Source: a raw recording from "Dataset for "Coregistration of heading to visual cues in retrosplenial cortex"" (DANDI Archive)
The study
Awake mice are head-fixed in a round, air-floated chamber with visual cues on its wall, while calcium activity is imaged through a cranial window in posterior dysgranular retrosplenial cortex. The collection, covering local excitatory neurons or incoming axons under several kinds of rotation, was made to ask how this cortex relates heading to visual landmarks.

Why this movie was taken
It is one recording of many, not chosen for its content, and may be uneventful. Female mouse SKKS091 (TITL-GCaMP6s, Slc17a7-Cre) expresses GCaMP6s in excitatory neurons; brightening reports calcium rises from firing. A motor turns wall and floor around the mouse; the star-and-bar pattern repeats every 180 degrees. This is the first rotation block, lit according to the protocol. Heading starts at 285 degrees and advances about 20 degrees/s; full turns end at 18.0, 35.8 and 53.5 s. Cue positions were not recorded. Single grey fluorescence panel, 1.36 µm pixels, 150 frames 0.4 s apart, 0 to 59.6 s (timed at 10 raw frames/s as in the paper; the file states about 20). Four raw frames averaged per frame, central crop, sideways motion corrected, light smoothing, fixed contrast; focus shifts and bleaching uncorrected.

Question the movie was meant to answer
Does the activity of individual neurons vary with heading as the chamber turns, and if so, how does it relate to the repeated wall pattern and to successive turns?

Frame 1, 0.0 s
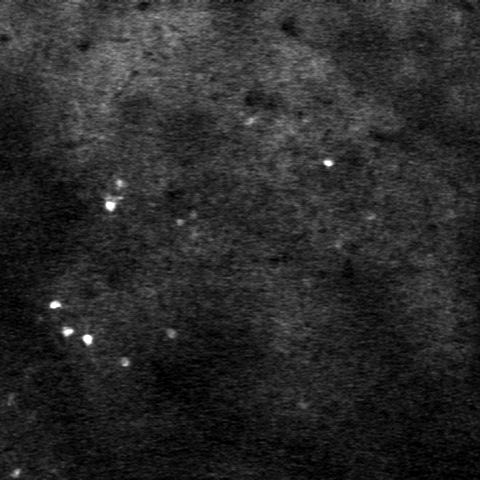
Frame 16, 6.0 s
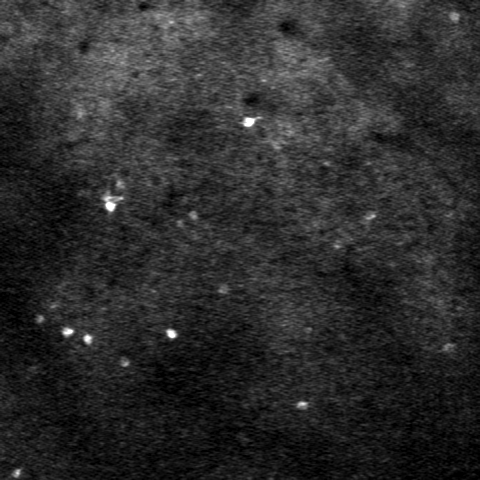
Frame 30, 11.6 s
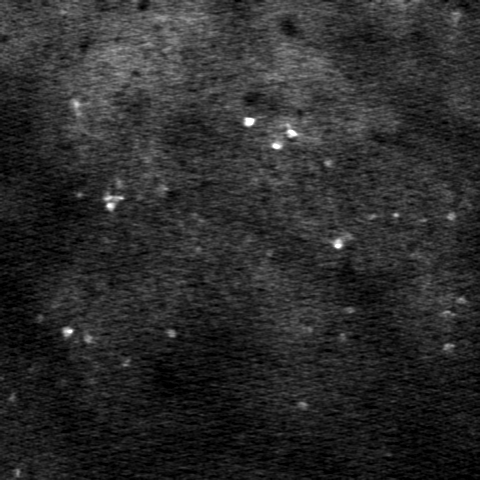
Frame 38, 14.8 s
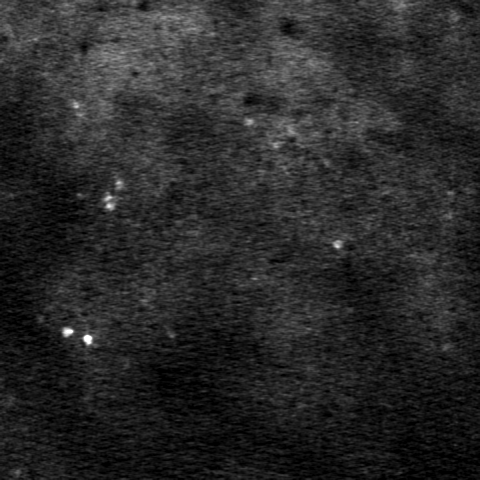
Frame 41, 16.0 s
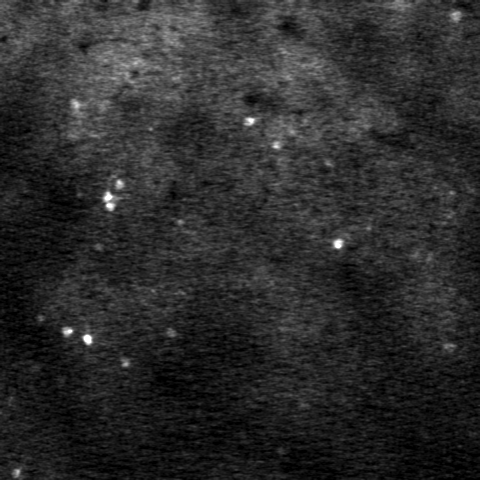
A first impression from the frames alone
The opening isolated cell may follow a half-turn rhythm that fails on the third turn. Seen: it is bright at 0, about 8.4, 25.2 and 35.6 s. The sheets also show it weakly at 16.0-18.4 s, an episode the notes counted as silence, and very faintly at 54.4 s. Episodes therefore fall near 0, 8.4, 17, 25, 35.6 and 54 s, close to multiples of the half turn of about 8.9 s, with the slot near 44 s missing. It is also visible at 11.6 and 27.2-28.0 s, so the episodes are broad. Inference: this may be the best candidate here for a repeated-view response with variable gain, perhaps adapting. The weak episodes are near the noise, and depth drift could also explain the decline.

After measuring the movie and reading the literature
One neuron answers most repeat views, unevenly
As a chamber whose wall repeats the same pattern turned around a mouse, one brain cell brightened on six of seven passages of the same view, four strongly and two weakly; the original study already describes such two-peaked cells, and why the strength varies is untested.

Three tests that would settle the cause could not be run: this cell in darkness, in later blocks with the same wall, and under a single cue. One that could be run weakened the case: the excess of similar cells does not hold in other mice.

The mouse sits still while a wall bearing the same pattern twice turns around it about every 17.9 s, so a cell answering a view should fire twice a turn. The isolated cell does so on six of seven passages. It flares strongly at 0, 8.4, 25.6 and 35.6 s and weakly at 54 s, with a marginal bump at 16.4 s on a plateau from 11 to 19 s. Near 44.6 s there is at most a faint rise, possibly spill from a neighbour. A low threshold also finds an off-rhythm peak at 11.2 s.

The six peaks fall within 76-119 degrees once headings are folded by 180 degrees. Half-turn modulation explains 35 percent of the variance, whole-turn modulation 0.7 percent. Shifting each turn separately gives p=0.006, and about 0.01 or less without the opening seconds. Corrected over 124 sites, q is only 0.19.

With random turn cuts, 31 of 121 sites in this movie pass a half-turn test, against a chance median of 5 (p=0.001). In the same mouse's movie not labelled as repeating, 2 of 90 pass. Her other repeated-pattern field gives 20 of 87, but 10 of 87 after background removal. Two other mice with the repeated pattern give 14 of 171 and 1 of 126, no more than chance. An earlier fixed-cut test had suggested that one of those mice agreed; that is withdrawn. The population support is therefore confined to one mouse.

The late weakness is not explained by field-wide defocus or bleaching: local image match is 0.880 in the missed slot, as good as in the strongest, and 85 of 124 sites were brighter in turn 3 than turn 1. Nor is it orderly adaptation, since a weak passage preceded two strong ones. Uneven strength is what is seen; running, arousal and gaze are untested causes. Clipping and gamma distort the amplitudes, but averaging cannot create a 9 s rhythm.

The source paper designed this experiment and reports two-peaked landmark and alignment cells. Twofold tuning is known in rats, and faster adaptation in retrosplenial than primary visual cortex is published. This is best read as a probable, unremarkable example of the paper's main result.

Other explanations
1. Chance spacing of sparse transients, about 30 percent. For: 5-6 events, q=0.19, chosen from many, 11.2 s off-slot peak at low threshold, no excess in two other mice. Against: p=0.006 with random cuts, p=0.008 without the opening event, 31/121 in the same field.
2. Adaptation contributing to the decline, about 25 percent. For: turn means 70, 46, 34; published faster adaptation in this cortex (PMC7438634). Against: not monotone; 85 of 124 sites were brighter in turn 3 than turn 1.
3. Focus drift or bleaching causing the decline, about 5 percent. Against: template correlation 0.79, 0.81, 0.81 by thirds; local correlation 0.865-0.880, with 0.880 in the missed slot; correlation with the cell -0.11. A small axial shift touching one cell is not excluded.
4. Mechanical or light artefact, about 4 percent. Against here: template and background half-turn shares 0.004 and 0.002; scattered preferred phases, vector length 0.1. For elsewhere: in 669 background carries 0.19 half-turn power, and removing it halves the count from 20 to 10 of 87.
5. Single-heading cell: not favoured; opposite headings both drive it, whole-turn share 0.007.
6. Running, arousal, gaze: unrecorded, may alter strength. Not testable.
Rivals 2, 3 and 6 concern the decline and can be true together with the main explanation.

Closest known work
Nearest: PMC10082791 (opened in part), the source: bimodal landmark and alignment cells under symmetric cues. Same phenomenon; it averages over turns. What is left as new is only the uneven turn-by-turn strength of one cell, which is not established as a phenomenon.
PMC7438634 (opened in part): mouse retrosplenial visual responses lessened within a session more than in V1 (0.35 against 0.11 in dF/F); gratings, not a rotating chamber. Covers much of the adaptation idea.
PMC9761682 (opened in part): rat retrosplenial twofold tuning in twofold-symmetric boxes; freely moving electrophysiology.
PMC6055052 (not opened, search abstract only): model of bidirectional retrosplenial cells.
PMC7064342 (not opened, search abstract only): visual landmark coding in mouse retrosplenial cortex.

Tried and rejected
Whole-trace circular shuffles: nearly blind. Earlier fixed-cut counts (635 26/171, p=0.023; 669 28/87; 652 7/126; 674 3/90; 726 6/227) were replaced by random-cut counts because fixed cuts were unstable; with random cuts 635 fell to 14/171, p=0.18, so its replication is withdrawn. Phase clustering in the main movie: none (vector length 0.1). Field-wide dimming or defocus: none. Matching the neuron in 674 and 669: best correlations 0.093 and 0.090 against 0.924 within the main movie, without rotation or mirror search. Turn-to-turn correlations (0.19, -0.06, 0.81) not relied on: the cut falls on an event.
Processing: four-frame averaging and light smoothing blur timing to 0.4 s but cannot make a 9 s rhythm. Fixed contrast clips the opening event and part of the 25.6 and 35.6 s events (up to 9 pixels), so true strengths differ more than shown; gamma 0.85 also makes amplitudes non-linear. The 60 s excerpt gives only 3.3 turns, which is the main limit. Focus was left uncorrected; tested above.

